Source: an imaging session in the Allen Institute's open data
# Serotonin axons mark the start of drinking in a motor cortex that did not need to learn

A thirsty mouse earned 150 rewards in 151 trials from a water spout driven by one neuron in its motor cortex. The score suggests mastery, but the neuron was most active in the opening trials, and the spout could arrive when it showed no sign of firing. What organised this patch of cortex was the act of drinking. Serotonin axons from the brainstem burst as the tongue went out, and about half of the recorded neurons followed over the next two seconds.

Twice, five of the six strongest of those neurons fell almost silent while the mouse went on drinking and the serotonin axons went on bursting. The long-range input followed the act, while these few local cells depended on something more. All measurements here come from 28 minutes in one mouse.

## The circuit and the task

Layer 2/3 of motor cortex combines input from the thalamus and from sensory cortex, and passes it to deeper neurons that command movement. Thin axons from the serotonin neurons of the raphe nuclei run through it. Raphe neurons are known to respond to rewards, and serotonin is often proposed to regulate cortical learning. What its axons tell motor cortex from moment to moment is less clear.

This six-month-old female carried a red calcium indicator, jRGECO1a, in cortical neurons. A virus aimed at the dorsal raphe six weeks earlier put a green one, jGCaMP8s, into the axons of neurons that make the serotonin transporter. A two-photon microscope recorded both colours 19 times a second, 130 µm deep in primary motor cortex, near the top of layer 2/3. The field was about 550 µm wide and yielded 115 neurons, a sample that favours active cells, and seven short stretches of axon. Activity is given as a percentage of resting fluorescence for neurons and of average fluorescence for axons.

On each trial the spout withdrew and a tone sounded. Fluorescence from one chosen cell, the conditioned neuron, then stepped the spout back towards the mouth. If it arrived within 10 seconds, the next lick released water. No sound marked its arrival, and the tongue could often reach it earlier. The mouse typically drank with ten licks over about 1.4 seconds. It sat in a tube, so there was no running to measure, and no record of its limbs or pupil is available. It had been on restricted water for 13 days, and its earlier training is unknown.

## Serotonin axons fire as licking begins

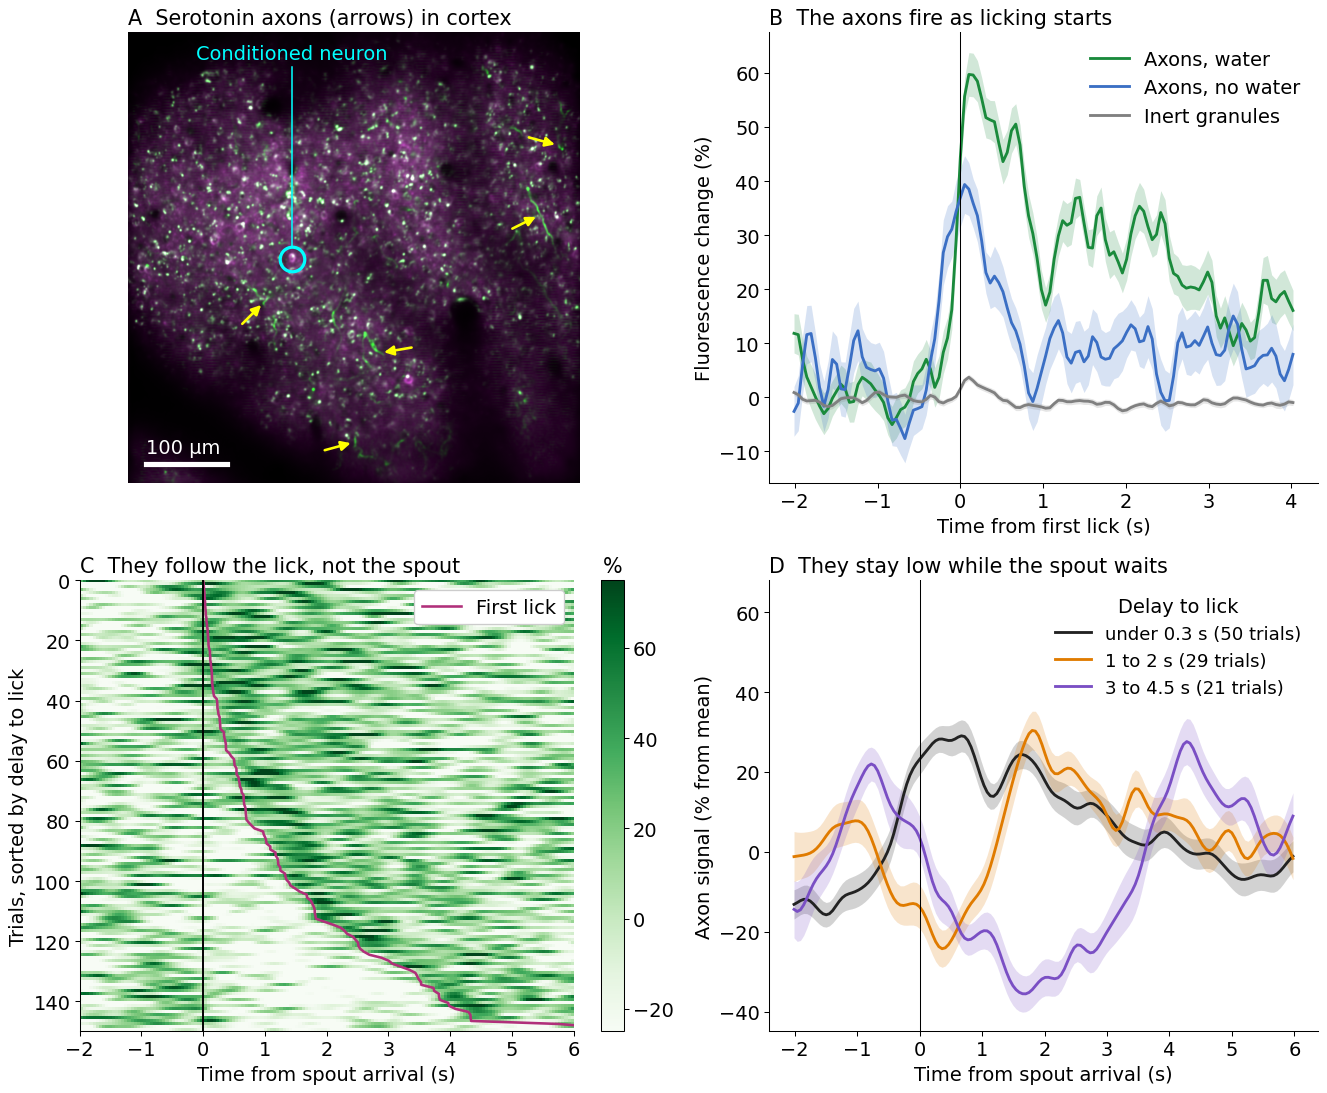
The axons (arrows in panel A) gave an abrupt burst when the mouse set about drinking (panel B; shading is the standard error). In the 106 drinking bouts that followed a pause in licking, their fluorescence rose by 55% in the half second after the first lick, and it rose in 99 of them. The five clearest stretches, up to 460 µm apart, each rose by 47 to 63%. The other two were too faint to judge. The stretches could be branches of very few raphe neurons.

Water did not start the burst. The signal was halfway to its peak some 40 to 60 milliseconds before the tongue touched the spout and opened the valve. That is about one image frame before contact, and too early for a response to taste. The axons also gave a smaller burst, about 30%, in 64 bouts of licking that earned nothing. It was stronger for premature licks at the approaching spout (about 40%) than for stray licks after drinking (16%).

What followed differed more with the outcome. Between 1.2 and 2.5 seconds after the first lick, the axons were still 31% up on rewarded bouts and 10% or less on dry ones. Dry bouts were much shorter, about three licks, so this later plateau could reflect either the water or the longer action.

Thin axons are easily pushed in and out of focus, and the brain shifted by about 0.8 µm just as the burst began. Motion is nevertheless an unlikely explanation. Inert fluorescent granules in the same images changed by 2% on average, some brightening and some dimming by up to 28%, whereas all five clear axons brightened by more than that. Larger shifts did not bring larger bursts. Discounting everything that covaried with tissue movement still left a rise of 30%. Light from the red indicator barely leaked into the green signal.

The probable source is input to the raphe that accompanies the start of an action, or the arousal that comes with it. This agrees with work in other cortical areas, where serotonin axons fire transiently when a mouse starts to run and follow pupil size more closely than running speed (Yogesh and Keller, 2025).

## The axons stay low while water waits

The mouse was often slow to collect. Its median delay after the spout arrived was 0.7 seconds, but on 47 trials it left the spout untouched for more than 1.5 seconds, and once for 6.5. These trials separate the chance of water from the act of taking it.

The burst moved with the lick (panels C and D). During the long delays the axons sat 22% below their session average. This appears to be simply their resting level, because they were just as low in the lull before a premature lick, when no water was available. On the slowest trials they had also been active just before the spout arrived, perhaps during an attempt made too soon.

In mice trained to wait for sugar, most dorsal raphe serotonin neurons fire steadily through the wait (Li and colleagues, 2016). These axons showed no such rise. The difference may lie in the branch of the serotonin system that reaches motor cortex. It may equally be that this mouse was not waiting in the same sense, since nothing made it wait and it may not have noticed the spout's last small step.

Licking was not the axons' only occasion to fire. They rose by 19% at the start of a trial, when the spout withdrew and the tone sounded, even if no lick followed. Well away from licks and trial starts, they still rose and fell with the average activity of the local neurons, with a correlation of 0.56. The granules showed no such relation. Several individual neurons followed the axons with correlations of about 0.4, against 0.07 for the typical cell. Axons and cortex probably share a drive from small movements or arousal. Nothing here shows that serotonin caused the cortical activity.

## Cortical neurons divide the drinking bout among them

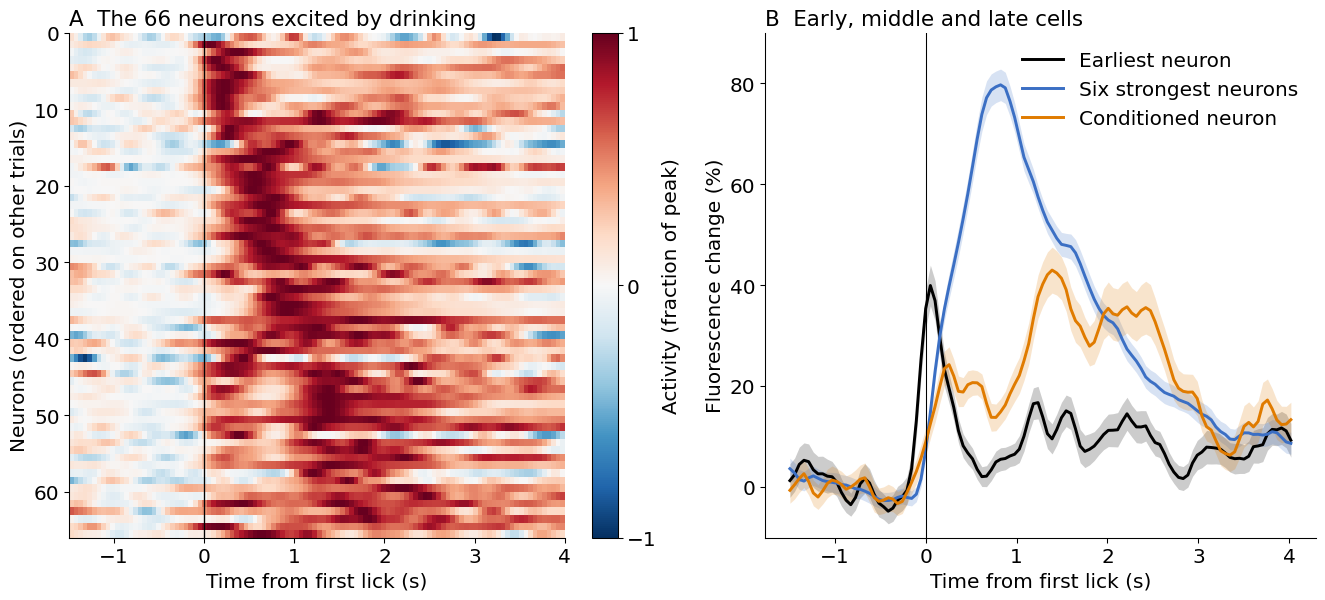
Drinking excited 66 of the 115 neurons and suppressed five. The fine processes surrounding the cells brightened too, but 51 neurons remained excited under the strictest allowance for that background. Dry licking excited roughly half as many neurons as drinking, and the start of a trial only a handful. On the 65 trials where the spout arrived at least a second before the lick, its arrival excited none. Licking helped to predict the activity of 49 neurons on trials set aside for testing, while spout arrival helped for one.

Most of the excited cells began together, with 45 of the 66 halfway to their peak by a quarter of a second after the first lick. They peaked at different times, however (panel A). Seventeen peaked within half a second, 26 in the next half second, and 23 later, around or after the end of the bout. Their order held across alternate trials, with a rank correlation of 0.69.

Their strength was very uneven. The typical excited neuron brightened by 9% over the first two seconds, while the six strongest brightened by 33 to 84%. These six lay up to 500 µm apart, yet they peaked together, 0.5 to 0.9 seconds into the bout (panel B). Their pairwise correlation was 0.53, against 0.03 for a typical pair of neurons, although their cleaner signals account for some of that gap.

A likely basis for the sequence is that drinking has parts: the mouse braces, laps, stops and settles. Neurons that receive commands or sensory feedback for different parts would peak in turn, without needing to trigger one another. Calcium also accumulates, so a cell that merely fires for longer will peak later.

## Almost nothing builds up before the mouse acts

Motor cortex is known for preparatory activity that grows ahead of a movement. None was detectable in this patch before drinking. Between 0.6 and 0.2 seconds before the first lick, no neuron was reliably above its earlier level, and neither were the axons. That held even after the long delays, when the mouse chose its own moment. The population reached half of its initial rise about 25 milliseconds after tongue contact. On dry bouts the axons rose earlier, about 0.2 seconds before contact, perhaps because the first reach of the tongue fell short and went unrecorded.

About six neurons became active in the last tenth of a second before a rewarded lick, a rough count at this frame rate. One was clearly the earliest. It reached half height about 70 milliseconds ahead of the lick, peaked at roughly 40%, and was back below half within about a quarter of a second, while licking carried on (black trace in panel B). It also responded at the start of trials. It seems to signal that an action is beginning.

Even this cell led the brain's twitch at the start of licking by less than one image frame. The axons led the cortical average by about 70 milliseconds, but different indicators could produce a gap of that size. One guess is that the decision to lick was made elsewhere, with these superficial cells receiving news of it. A weak build-up of a few spikes could have gone undetected.

## The strongest drinking cells can drop out while drinking continues

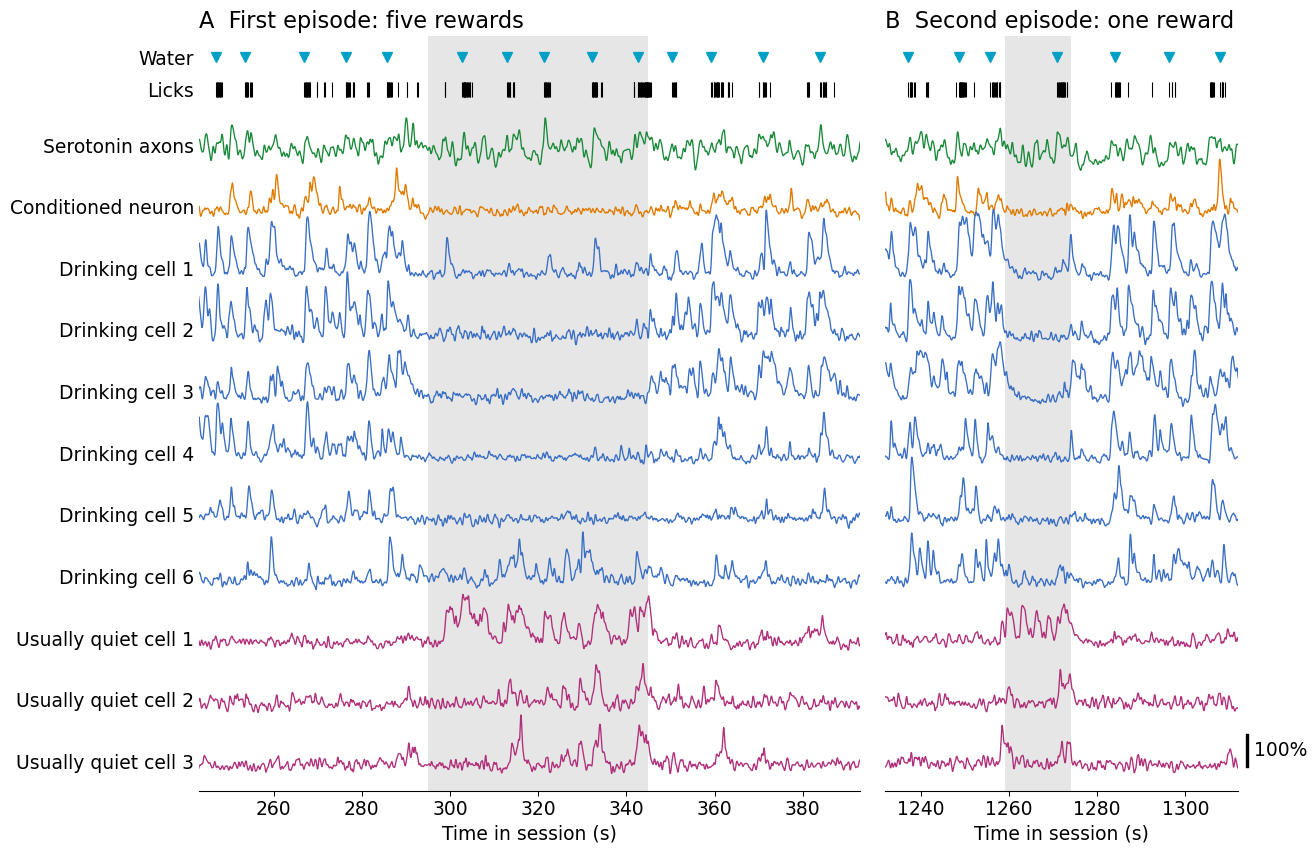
About five minutes in, part of the circuit changed state for some 50 seconds (grey band in panel A, with the six strongest cells in blue). Sixteen minutes later it did so again for about 15 seconds (panel B). The mouse collected six rewards during these episodes.

At those rewards the six strongest cells averaged 11% above rest, compared with 66% at all the others. Five of them lost most or all of their response, while the sixth kept about 60% of it. The conditioned neuron went from 36% to zero. Meanwhile a neuron that was nearly silent for the rest of the session fired again and again, and its activity during drinking went from 8% to 100%. Two other usually quiet cells went from 10% or less to about 50%. The remaining 60 drinking cells responded, on average, as usual.

The two episodes look like the same state revisited. Their patterns of activity across all 115 neurons correlated at 0.85, while no other part of the session matched the first episode better than about 0.5.

The mouse had not lost interest. It made 12 licks in the first two seconds of these rewards, against its usual ten. The serotonin burst persisted, at 78% against 44% for all other rewards, including those that came amid licking. Six rewards cannot establish that difference. The surrounding mesh of cortical processes brightened as much as ever. Nor had the cells slipped out of focus, which changed by less than a tenth of its drift over the session.

So most of the cells that look most like licking neurons are not needed at their usual strength for licking, and water alone is not enough to drive them. One guess is that they represent a forelimb or body movement that usually accompanies drinking, and that the mouse twice adopted a different posture. An internal switch between competing groups of neurons is also possible. In other work, layer 2/3 neurons of motor cortex encode even equivalent grasps differently in different contexts (Omlor and colleagues, 2019).

## The spout arrived even when the conditioned neuron was silent

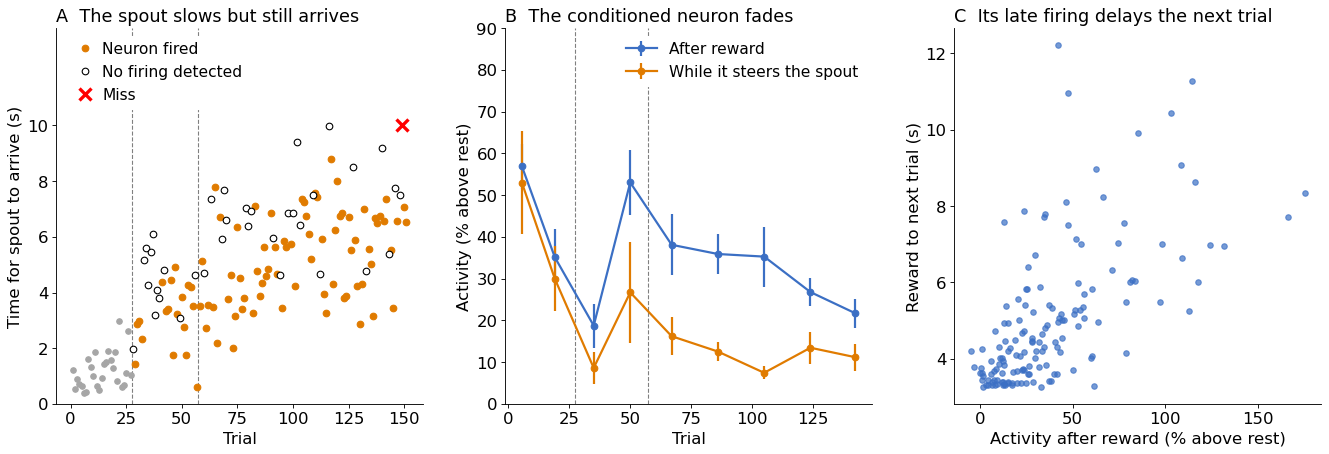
The conditioned neuron did influence the spout, which followed its signal within about a tenth of a second. The task was made harder twice, at trials 28 and 58 (dashed lines), when the gain from fluorescence to spout speed was cut to 39% and then 27% of its starting value. The median travel time lengthened from 1.0 second (grey dots in panel A) to 3.7 and then 5.9 seconds. Yet the mouse missed only once.

The reason is that the threshold for moving the spout lay at the cell's resting brightness. When the cell was silent, measurement noise alone crossed that threshold on 51% of frames. In the last 94 trials the spout took 3.5 steps a second while the cell was visibly firing and 1.3 steps a second while it was not. It needed only nine steps in 10 seconds, and 77% of its steps came without detectable firing.

After the first cut in gain, 35 of 123 successful trials contained no clear burst from the neuron. That count ranges from about 10 to 45 with the definition of a burst, and isolated spikes may have been missed. The two silent episodes give the clearest test, because the cell's trace was flat and all six trials still succeeded. Five were at the middle gain and took 4 to 6 seconds. The one at the lowest gain took 9.9 seconds, so by then noise alone could be barely enough. At that gain, trials with a burst were about 1.3 seconds faster than those without.

## The conditioned neuron faded early, then fired most when firing was costly

Mice trained on this task increase the conditioned neuron's activity, on average 2.2-fold within 40 trials and especially just before reward, while most of its neighbours change little (Daie and colleagues, 2026, preprint). This cell went the other way (panel B). In the last second before reward it averaged 26% above rest during the first 27 trials and 10% during the last 94. In the first second after the tone it went from 38% to 17%, the second largest fall among the 115 neurons.

Most of the fall after the tone came at once, from 70% in the first seven trials to 26% in the next twenty, before any cut in gain. Early trials were also so short that licking often intruded on that second. Without such trials the fall was from 25% to 15%, too small to tell from chance. The typical neuron did not change, but three of the strongest drinking cells lost a similar amount after the tone while keeping their drinking response. This looks like a mouse settling down after an eager start, more than a change aimed at one cell.

The cell was a late member of the drinking sequence, with its main peak 1.4 seconds after the first lick. In the first 27 trials it was about as active while steering the spout as after reward. In the last 94 it averaged 31% above rest in the three seconds after reward and only 12% while steering.

That timing had a price, because the task did not begin a new trial until the cell fell quiet. After its weakest quarter of responses, the next trial came 3.6 seconds after the reward. After its strongest quarter, it came 6.1 seconds after (panel C). Strong firing after reward could therefore cost as much time as a burst during the trial saved.

It is tempting to think that the circuit learned to quieten the cell, and the pause between trials did shorten from 5.5 seconds in the first 27 trials to 3.4 in the last 31. But the cell's resting fluorescence also dimmed by about 13%, which would shorten the pause by itself. The simplest reading is that success needed little from this neuron, so there was little to push its activity up.

## What the session suggests

In this mouse, serotonin axons in motor cortex burst as an action began, whether they followed the movement itself or the arousal that came with it. They did so with water and, more weakly, without it, and they kept doing so when the strongest local cells dropped out. They gave no burst for the spout's uncued arrival, the outcome that the conditioned neuron was meant to produce.

If serotonin helps to decide which cortical activity gets strengthened, a burst with this timing would coincide with the cells of the drinking sequence. It would often come seconds after the activity that moved the spout. That is a guess, and a session in which reward came so easily cannot test it. Whether these axons begin to signal success once a mouse has to earn it remains open.

